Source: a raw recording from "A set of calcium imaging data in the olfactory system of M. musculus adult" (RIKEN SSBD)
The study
The authors use in vivo two-photon GCaMP imaging at several stages of the mouse olfactory system and compare activity during nasal airflow (natural breathing, artificial sniffing or continuous flow) and during odors at several dilutions.

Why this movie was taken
It is one of a series of trials with valeraldehyde or benzaldehyde under periodic or continuous airflow. This trial is labelled valeraldehyde 1:100 with periodic airflow, one artificial sniff per 0.6 s (odor, dilution and airflow inferred from file labels, the airflow also from the series' signals). The tissue is olfactory bulb, mitral/tufted cells, inferred to be dendrites in glomeruli; GCaMP variant not recorded. Both panels show the same 509 x 24 µm strip, 0.66 µm per pixel, enlarged 3x. Top: gray fluorescence, lightly smoothed. Bottom: dF/F against the mean of 39-44 s, 4 µm blur: black no change, red +30%, yellow +80%, white +150% or more, blue -25%, cyan -50%. There are 407 frames, 0.106 s apart, each the mean of 3 scans, covering 39.0 to 82.1 s of the recording. Stimulus times are unknown, and no breathing trace is supplied. Motion and bleaching are not corrected and detector offset is not subtracted, so drift, focus change or bleaching can affect dF/F.

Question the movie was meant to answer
Does fluorescence in different parts of the strip change during the trial, in which direction, when, and does it follow the sniff cycle?

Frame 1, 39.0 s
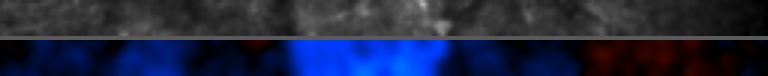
Mitral and tufted cells are the output neurons of the olfactory bulb. Each sends an apical dendrite into a glomerulus, where its tuft receives glutamate from olfactory sensory neurons that share one receptor type, while periglomerular and other interneurons inhibit both partners. GCaMP in these tufts reports calcium that enters during synaptic input and spiking. From other work, sensory neurons can respond to airflow itself, probably mechanically, so a glomerulus can pulse with each sniff before any odor arrives. The experiment asks how valeraldehyde changes that rhythm: it may excite some glomeruli, inhibit others, or shift their timing. At about 0.1 s per frame, a 0.6 s sniff gets five or six samples, enough to follow slow calcium swings but not spikes.

Here one central domain, roughly 100 µm wide and so probably a single glomerulus, sits about 25% below its own 39-44 s mean, while its neighbors differ only slightly, some a little below and one to the right a little above. Such sharp edges argue against a focus shift across the whole strip. Because the reference includes this frame, the domain must become brighter within the next 5 s. It may be in the trough of a sniff-locked cycle, but one frame cannot separate that from a slower rise.

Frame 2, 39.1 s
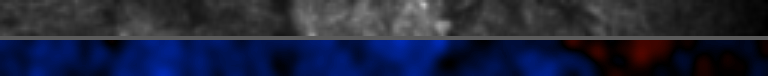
The tufts in the central domain are taking up calcium. In about 0.1 s they climb from roughly 25% below their reference mean to about 10% below, and the domain brightens in the raw fluorescence too. So quick a step favors the upstroke of a sniff-driven response over a slow drift, although the repeat at 0.6 s has still to be seen.

The rise spans the domain instead of starting in one dendrite, as expected if the tufts share input from converging sensory axons. In other work, glutamate spillover and gap junctions further synchronize mitral and tufted cells of one glomerulus, and their spikes spread back into the tuft. Those mechanisms are probable here but not resolved.

Neighboring tissue has not joined in yet: several parts dim slightly, perhaps because their calcium is still decaying or they follow another phase of the sniff. These dips are small enough to be noise or slight movement.

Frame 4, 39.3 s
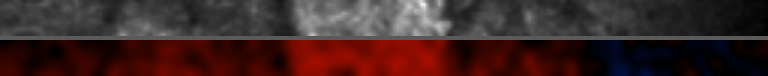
The central glomerulus reaches the crest of its calcium response and begins to recover. Its tufts go from below their mean to about 25% above it by 39.2 s, then ease to a little under 20% by 39.3 s. A climb from trough to crest in about 0.2 s, followed at once by a slower fall, fits a brief volley of sensory input, with calcium then being extruded and GCaMP releasing it. Presynaptic inhibition by periglomerular cells may help end the volley, but this movie cannot show that.

The tissue on both sides now joins in, but weakly and later: the far left is still slightly below its mean at 39.2 s and about 5% above it by 39.3 s. These dendrites probably follow a later sniff phase, as glomeruli do in other work, although scattered light or shared neuropil could contribute. The right end dips slightly, but it is dim, so this may be noise. One cycle does not yet establish a sniff rhythm.

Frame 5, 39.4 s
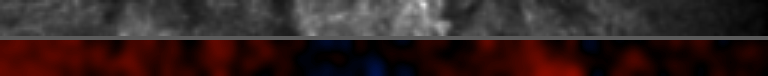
The central glomerulus is clearing its calcium while its neighbors stay raised. Its tufts drop from a little under 20% above their mean to about zero, with small patches just below, and the domain dims in the raw fluorescence with its texture nearly in place, so movement is an unlikely main cause. The fall of about 18 points in 0.1 s is roughly half the fastest step of the rise, 34 points. Sensory drive has probably ended, leaving extrusion and buffering to lower calcium; inhibition may help.

Tissue on the left holds about 10% above its mean, and a patch to the right of the glomerulus climbs to about 10-15%. Light scattered from the center should have faded with it, so these dendrites more likely carry their own, later signal. In other work, glomeruli differ in sniff phase through input timing and local inhibition. A second cycle is still needed to show that here.

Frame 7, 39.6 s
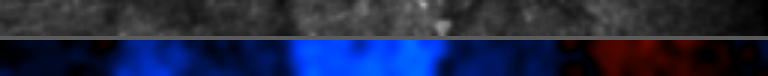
The central glomerulus has let its calcium fall back to the trough, completing what looks like one sniff cycle. Its tufts go from near their mean to about 16% below at 39.5 s and roughly 28% below now, close to their level 0.6 s ago. That fits the labelled airflow, though a second rise is needed. The full fall takes about 0.4 s, twice the climb: input probably arrives as a brief volley, then extrusion and GCaMP unbinding set the pace. A compact bright structure at the glomerulus edge, perhaps a cell body or thick dendrite, dims much less than the tufts around it, so the two do not share one focus change.

The left neighbors follow: one patch drops below its mean at 39.5 s, the rest by 39.6 s. Dendrites farther right stay about 6% above theirs, as some were at 39.0 s, so they probably lag in sniff phase.

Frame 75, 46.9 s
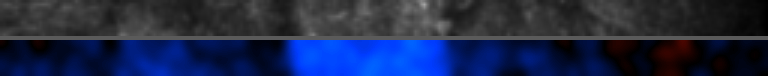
The central glomerulus is still following the airflow, with no sign yet of an odor response. It has fired once per cycle for twelve cycles since 39.6 s, 0.60 s apart, which establishes a rhythm at the labelled sniff period. Its tufts return to a trough about 27% below their mean, as deep as at 39.6 s. In the latest cycle they rose in roughly 0.2 s and fell over about 0.4 s, the earlier waveform, though the crest has eased from about 25% to about 19%. Sensory axons are probably delivering one volley per sniff, and the steady trough shows little lasting calcium buildup. Mild adaptation could lower the crest; uniform bleaching is less likely, since the far left does not fade.

Neighbors keep different phases: the nearer left patch peaked at about 46.5 s, the far left at 46.6 s, and dendrites farther right dipped slightly while the center was high. Input timing and local inhibition could both produce these offsets.

The compact structure at the glomerulus edge is dimmer than at 39.6 s: its calcium may have fallen, or it may have shifted slightly out of plane.

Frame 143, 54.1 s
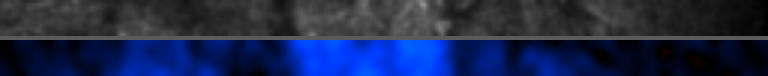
The central glomerulus keeps answering each sniff, twelve more times at 0.60 s intervals, so the tissue still shows no clear sign of an odor response. Its tufts climb from a trough about 30% below their mean at 53.4 s to roughly 20% above it at 53.6 s, then clear that calcium by 54.0-54.1 s. Timing matches the earlier cycles. The crests now range from about 16 to 20%, a few points below those of the first 5 s, so any adaptation is slight, and calcium removal keeps pace with each volley.

The phase order also persists: the nearer left patch runs about 0.05 s behind the center and the far left about 0.13 s behind it. Dendrites farther right run nearly opposite to the center, about 3% above their mean in its trough and 7% below near its crest. Small as it is, this dip repeats, which makes noise a less likely explanation than my 39.3 s note allowed. Each sniff may inhibit these dendrites through interneurons, or excite them late, but their rise is weaker at 54.1 s.

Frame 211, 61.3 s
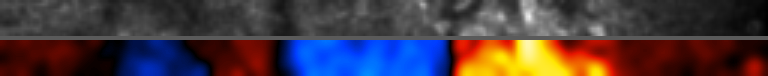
The tissue has passed through a strong new state that began at about 55.2 s and lasted ten sniffs, probably because valeraldehyde arrived. Just right of the central glomerulus, tufts that were near their mean pass the display's +150% limit over much of their area within about 0.2 s, with thick processes emerging from dim neuropil. Their average dips only to roughly 90-110% between later sniffs, so calcium does not clear before the next odor-laden sniff, as expected where the receptor binds the odor well. Dendrites farther right reach 75-88% each sniff, now almost in step with the center.

The recruitment is broad, but its time course is local. The far left and the tissue beside the center surge past 100% at 55.5-55.7 s, then drop to about 10-25% by 56.4 s, which suggests fast adaptation or recruited inhibition. The nearer left patch stays raised, and its pulses move from just after the center's to just before. The central glomerulus crests at 36-38% on the first two sniffs and settles back to its earlier 20%, so odor adds mainly a brief boost there. Such different courses argue against a focus shift.

At 61.3 s the right-hand tufts are at about 70%, below every earlier dip, so odor drive is probably ending.

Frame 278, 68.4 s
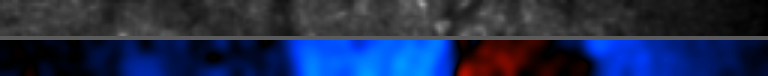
Valeraldehyde is probably gone or clearing, and its removal has left the tissue depressed while the airflow rhythm goes on. The central glomerulus shows no crest for the sniff due near 61.5 s and sinks to about 45% below its mean at 61.8 and 62.4 s, deeper than any earlier trough. Its crests then recover from about 31% below the mean at 62.1 s to near the mean by 65 s and about 2% above it at 68.1 s, with troughs near 35% below. A drop at odor offset that mends over about 3 s is not bleaching. The nearer left patch dips with it and regains crests of about 13%.

The tufts to the right lose their sustained calcium by 61.9 s, then pulse up to about 40% at 64.1 s and about 20% by 68.2 s, some 0.15 s after the central crest, so residual odor may still add drive to each sniff.

Dendrites farther right fall to about 27% below their mean near 62.5-63 s and recover only to 15-23% below, still rippling by a few percent with each sniff. After-inhibition, reduced sensory release or a calcium-activated potassium current could hold them down. In other work, suppressed mitral/tufted calcium nearly always came with suppressed glutamate input [PMC8059884], which favors reduced input. Their sharp border argues against a general focus change.

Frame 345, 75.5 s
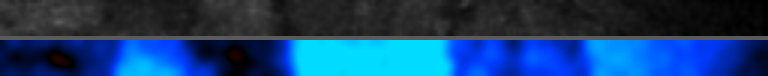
The tissue has lost its sniff rhythm, probably because the airflow pulses stopped just after 73 s. Until then the central glomerulus kept firing each sniff, with crests of about 2-8%. After its last crest at 72.8-72.9 s it falls without another rise, and by 73.8 s it settles at about 50% below its mean, the display's limit. Without volleys from sensory axons, its tufts rest below their usual troughs, so calcium or tonic input probably carried over from sniff to sniff.

The tufts right of the center have lost their residual pulses and rest about 20-30% down. Dendrites farther right step from roughly 15-20% down to about 33% down as the pulses end. Their depression while pulses continued therefore had another cause, and lost airflow drive now adds to it.

A left patch is also 30-45% down, while the far left and tissue beside the center stay near their means. That patchiness argues against bleaching or defocus alone, and suggests that glomeruli differ in how much airflow sustained them. Strong, lasting inhibition remains possible.

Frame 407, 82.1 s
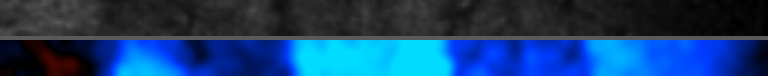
The tissue stays in its quiet state, so the tufts have probably settled at a resting level without airflow pulses. The central glomerulus remains about 45-50% or more below its mean throughout, with no crest in either signal. A band inside it lies just above the display's limit, a change too small to call recovery. The left patch and the dendrites farther right also hold near their 75.5 s levels.

This plateau weakens my suggestion of lasting inhibition, which would probably have faded over several seconds, and progressive bleaching, which should have kept lowering the signal. Absent sensory drive explains it more simply, although the airflow was not recorded. Tissue between the left patch and the center is now about 10% below its mean, which could be slow drift, while the far left stays near its own or slightly above.

Across the trial, then, airflow pulses probably sustained the central glomerulus, whereas odor recruited the whole strip, most strongly and lastingly the tufts to the right of the center.

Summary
Mitral and tufted cell dendrites collect sensory axon input in glomeruli, under inhibition by interneurons. GCaMP reports the resulting calcium. Until about 55 s, the central glomerulus took up calcium in about 0.2 s of each 0.6 s cycle and cleared it over about 0.4 s, swinging from about 25-30% below its mean to 15-25% above. Neighbors pulsed weakly at other phases.

At about 55.2 s, probably with valeraldehyde, calcium rose across the whole strip for ten sniffs. The tufts right of the center stayed high throughout, with pulses on top. Dendrites farther right pulsed strongly, almost in step with the center. The far left and tissue beside the center surged past 100% and fell back within a second. The center was boosted mainly during the first few sniffs.

After the last odor sniff, at about 60.9 s, the center sank to 45% below its mean and recovered in about 3 s to weaker pulses, while the farther-right dendrites stayed depressed. Pulses ended just after 73 s, probably because pulsed airflow stopped, and by 73.8 s the center lay about 50% below its mean, where it stayed to 82.1 s.

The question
The movie answers this well for direction, timing and rhythm. The central glomerulus cycles every 0.600 s up to 55 s, matching the labelled airflow; the left patch lags it by about 0.05 s, the far left by 0.13 s and the farther-right dendrites by nearly half a cycle. Without an airflow trace, absolute phase cannot be fixed. From 55.2 to 61 s every part rises: the right-hand tufts beyond 150% in places, the farther-right dendrites to 75-88% per sniff. The farther-right dendrites then fall to 27% below their mean and recover only to about 15-20% by 73 s. After 73 s most tissue falls and pulses stop, while the far left stays near its mean. Odor and airflow times are inferred. Slow drift or bleaching may contribute to small declines.

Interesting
1. Farther-right dendrites stay depressed for about 12 s after odor while the center still pulses, so lost airflow cannot be the cause. A valeraldehyde trial under continuous airflow, in what looks like the same field, shows a similar drop there and a shorter one in the center, so airflow pulses are not required. Reduced sensory input, local inhibition or potassium currents could cause this; suppressed mitral/tufted calcium usually accompanies suppressed glutamate input in other work [PMC8059884]. Confidence: moderate. Test: image sensory axon calcium or glutamate release, and block GABA receptors.

2. The central glomerulus falls below its usual troughs when pulses end, so sniffing probably sustains calcium or tonic input that does not clear between sniffs. Its brief low after odor comes close to this floor. Confidence: moderate, because detector offset affects the percentages. Test: vary sniff interval or use single sniffs, with a calcium-insensitive reference dye.

3. Odor changes sniff timing: the farther-right dendrites go from nearly opposite the center to within about 0.04 s of it, and the nearer left patch from 0.05 s behind to 0.05 s ahead. Odor-driven input may reach these glomeruli earlier in the sniff than airflow-driven input, though inhibition could shift timing too. Confidence: moderate for the shift, low for the cause. Test: record airflow, compare odor-free trials of equal length, and silence periglomerular or short-axon cells.

